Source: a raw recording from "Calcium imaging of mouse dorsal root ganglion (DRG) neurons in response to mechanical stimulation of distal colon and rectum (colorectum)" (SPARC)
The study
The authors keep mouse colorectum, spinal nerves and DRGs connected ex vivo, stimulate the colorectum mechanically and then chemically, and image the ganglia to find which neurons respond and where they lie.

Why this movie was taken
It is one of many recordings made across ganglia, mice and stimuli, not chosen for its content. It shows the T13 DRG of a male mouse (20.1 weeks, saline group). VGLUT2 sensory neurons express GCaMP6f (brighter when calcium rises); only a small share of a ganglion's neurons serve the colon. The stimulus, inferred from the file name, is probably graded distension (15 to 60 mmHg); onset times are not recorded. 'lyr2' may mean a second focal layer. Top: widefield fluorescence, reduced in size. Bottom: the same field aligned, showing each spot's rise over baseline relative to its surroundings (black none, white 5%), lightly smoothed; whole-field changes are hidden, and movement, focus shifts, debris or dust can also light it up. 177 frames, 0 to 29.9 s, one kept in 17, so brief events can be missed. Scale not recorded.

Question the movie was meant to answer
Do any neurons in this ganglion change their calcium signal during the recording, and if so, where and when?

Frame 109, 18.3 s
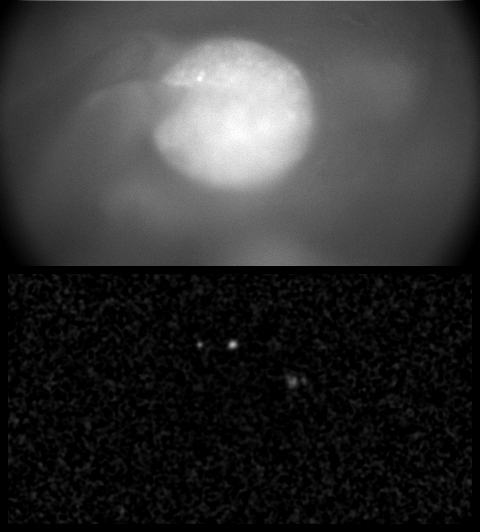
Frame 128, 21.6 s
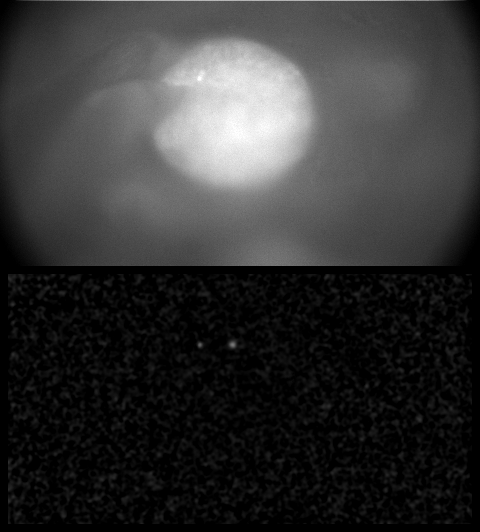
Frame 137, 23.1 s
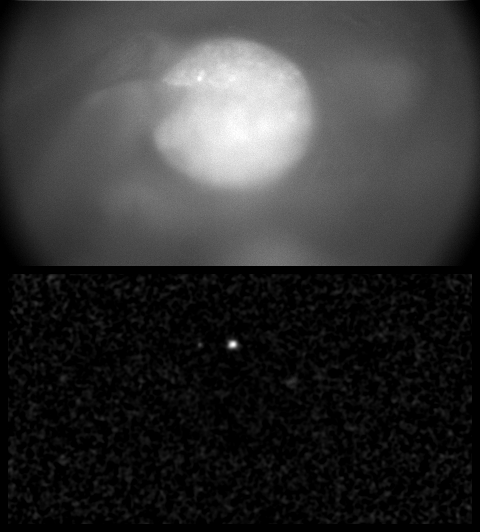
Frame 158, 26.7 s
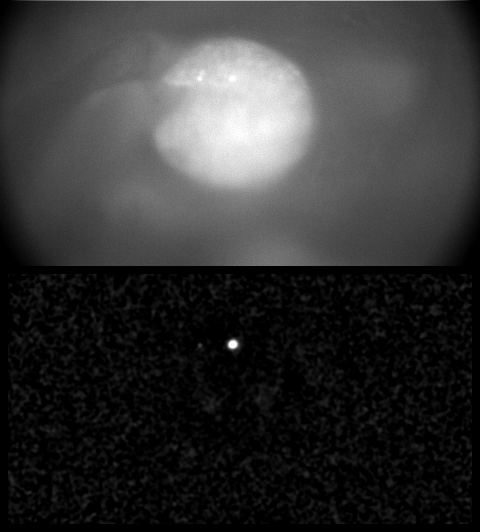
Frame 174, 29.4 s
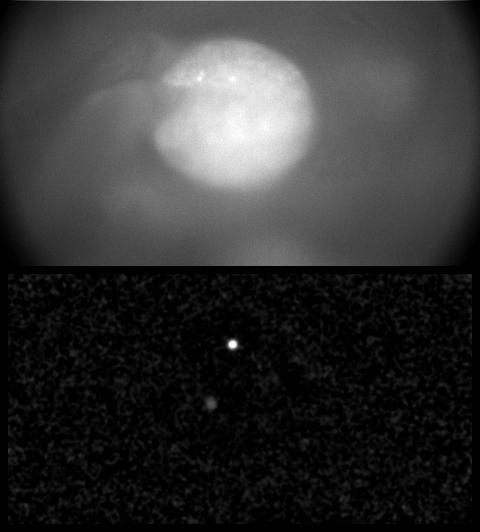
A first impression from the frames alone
One neuron escalates in steps to a lasting high calcium level and does not adapt within the recording. Seen: the soma rises faintly at about 17.0 s, jumps at 18.3 s, peaks again near 20.4-20.6 s and dips at 21.2-21.6 s. It then climbs past the 5% ceiling by 23.8 s and stays there to the end. It also becomes visible in the raw image, in a place where no soma stood out at the start. The pinpoint on the nearby bright body fades over the same period, so the two do not share a focus change. Established: spiking opens somatic calcium channels, and repeated spikes sum in GCaMP6f. Inference: firing rises in stages, as expected of a higher-threshold or slowly adapting afferent under graded pressure. A soma entering self-sustained bursting, or one that clears calcium slowly, would look similar. The lack of decay over more than 6 s contrasts with the roughly 1 s events of the notch neuron.

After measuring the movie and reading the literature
One sensory neuron stays bright after two-stage rise
One cell in a mouse sensory ganglion brightened in two stages and stayed bright for the last six seconds; this is very likely a real calcium signal, but nothing ties its steps to gut pressure, and other cells in the same ganglion show similarly long signals.

First, what is missing: one cell, one recording, no pressure log, no repeat, no nerve block. Whether colon pressure drives this cell is untested.

What is seen is solid. One soma leaves baseline at 16.8 s, reaches a fluctuating shelf near 3.7%, dips to 2% at 21.2-21.6 s, climbs between 22.4 and 24 s and stays near 8.7% to the end. Its range is 9.9%, against at most 1.0% at 164 sites away from known active spots. The spot keeps its place and width, and local contrast runs opposite to it (r = -0.59). One result goes the other way: the trace correlates 0.89 with a slow sideways drift, but that drift is under 0.3 px and moves other sites little. Two rises fit better than one ramp, though the margin shrinks from 94 to about 10 BIC units when noise autocorrelation is modelled. The plateau sags after 26 s, so 'does not adapt' is only roughly true.

Raw-data handling: one frame in 17 was kept, so single spikes are lost and sampling could shape the shelf's fluctuations; reduction in size mixes in neighbouring light and lowers the percentage. Neither makes a 6 s local plateau. The display panel's clipping was avoided by using the raw panel.

What keeps calcium high is inferred. The dip decays in about 0.7-1.0 s, and the laboratory reports recovery in 1-2 s and summation above 0.5 Hz. Continued calcium entry, most simply sustained firing, is likely; slow clearance at high calcium or damage is not excluded.

The link to pressure is weak. Published steps are 5 s each. Small tissue movements begin at 2.2-2.4 s in the three distension movies, not in the two shear movies. Four contiguous steps from there end near 22 s, as the largest rise begins; but later movements vary between movies. The cell did not rise under same-layer shear, which fits a distension-only afferent or a silent cell.

Long signals are common here: 11 of 25 selected active spots, in 4 of 5 same-ganglion movies, none in lyr3_1. The selection was by amplitude, and some are small or drift-correlated (r up to 0.92). A neighbouring but different neuron in lyr1_1 spans 8.5% and is bright at time zero.

The nearest paper, PMC6513768, already shows fused, rate-tracking signals in this preparation. The source text describes no such cell; its figures could not be seen. What remains new is one T13 example of unknown cause.

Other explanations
Causes of firing:
1. Higher-threshold or slowly adapting afferent following pressure: about 30%. For: late onset, no rise in same-layer shear, published 15-60 mmHg steps of 5 s. Against: if four contiguous steps began at the 2.2 s movement, they end near 22 s, before most of the largest rise. With gaps as in the L6 movie (pulses at about 1-5, 6.7-11, 12.4-16.5, 18-22 s) they end near 23-24 s. Different rig and animal, so weak evidence. Movements near 26.5-28 s in some movies would instead allow a later end of the stimulus.
2. Discharge outlasting the stimulus or self-sustained bursting: about 15%; single trial, no log.
Readings of the signal:
3. Slow clearance after a burst: about 10%; the dip decays in about 1 s, but clearance could slow at high calcium.
4. Injury or calcium overload: about 10%; a climb to a plateau fits; partial fluctuations argue weakly against; later fate unseen.
5. Focus, drift, debris or display: about 3%; r = 0.89 with x-drift speaks for it, size and local controls against.
6. Same cell as the bright lyr1_1 soma at x241: rejected; local texture registers at +1 px (r = 0.82), against 0.21 at the 9 px tested.

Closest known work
Nearest: PMC6513768 (opened): same laboratory, mouse line, preparation, stimuli; GCaMP6f sums above 0.5 Hz and its level tracks rate above 4 Hz; high-threshold muscular class. Differs: L5-S1; no lasting plateau in the passages read. What is left as new: one T13 example with a 6 s plateau of unknown cause.
PMC7991386 (opened): includes T13 and fused distension signals; no late sustained cell described in passages read.
PMC6288476 (opened, passages): review; splanchnic muscular afferents rare and faster adapting than pelvic; mesenteric ones often rapidly adapting. A lead for why a persistent T13 unit would be less expected; not a test.
PMC11017743 (opened, passages): ongoing activity in L4 DRG with GCaMP6s in vivo, 7.9% of neurons active in saline controls. Same kind of activity; different site, indicator, model.
PMC3791392 (opened, keyword passages): stretch-evoked calcium in colonic endings, not somata.

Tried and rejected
Same neuron as the lyr1_1 soma: rejected. Focus or movement: rejected as main cause, despite r = 0.89 with slow drift. Single ramp: disfavoured, by about 10 BIC units after noise correction, not 94. Pressure timing from tissue movement: not assignable; later steps differ by 1-2 s between movies. Ganglion mean as stimulus marker: uninformative. Automated onset times: failed positive control. My first-draft statement that other long signals are only 1-3.4% was wrong: it used a high percentile baseline; the lyr1_1 soma spans 8.5%, close to the 9.9% here. Searches for after-discharge or plateau in colonic DRG neurons found no match.

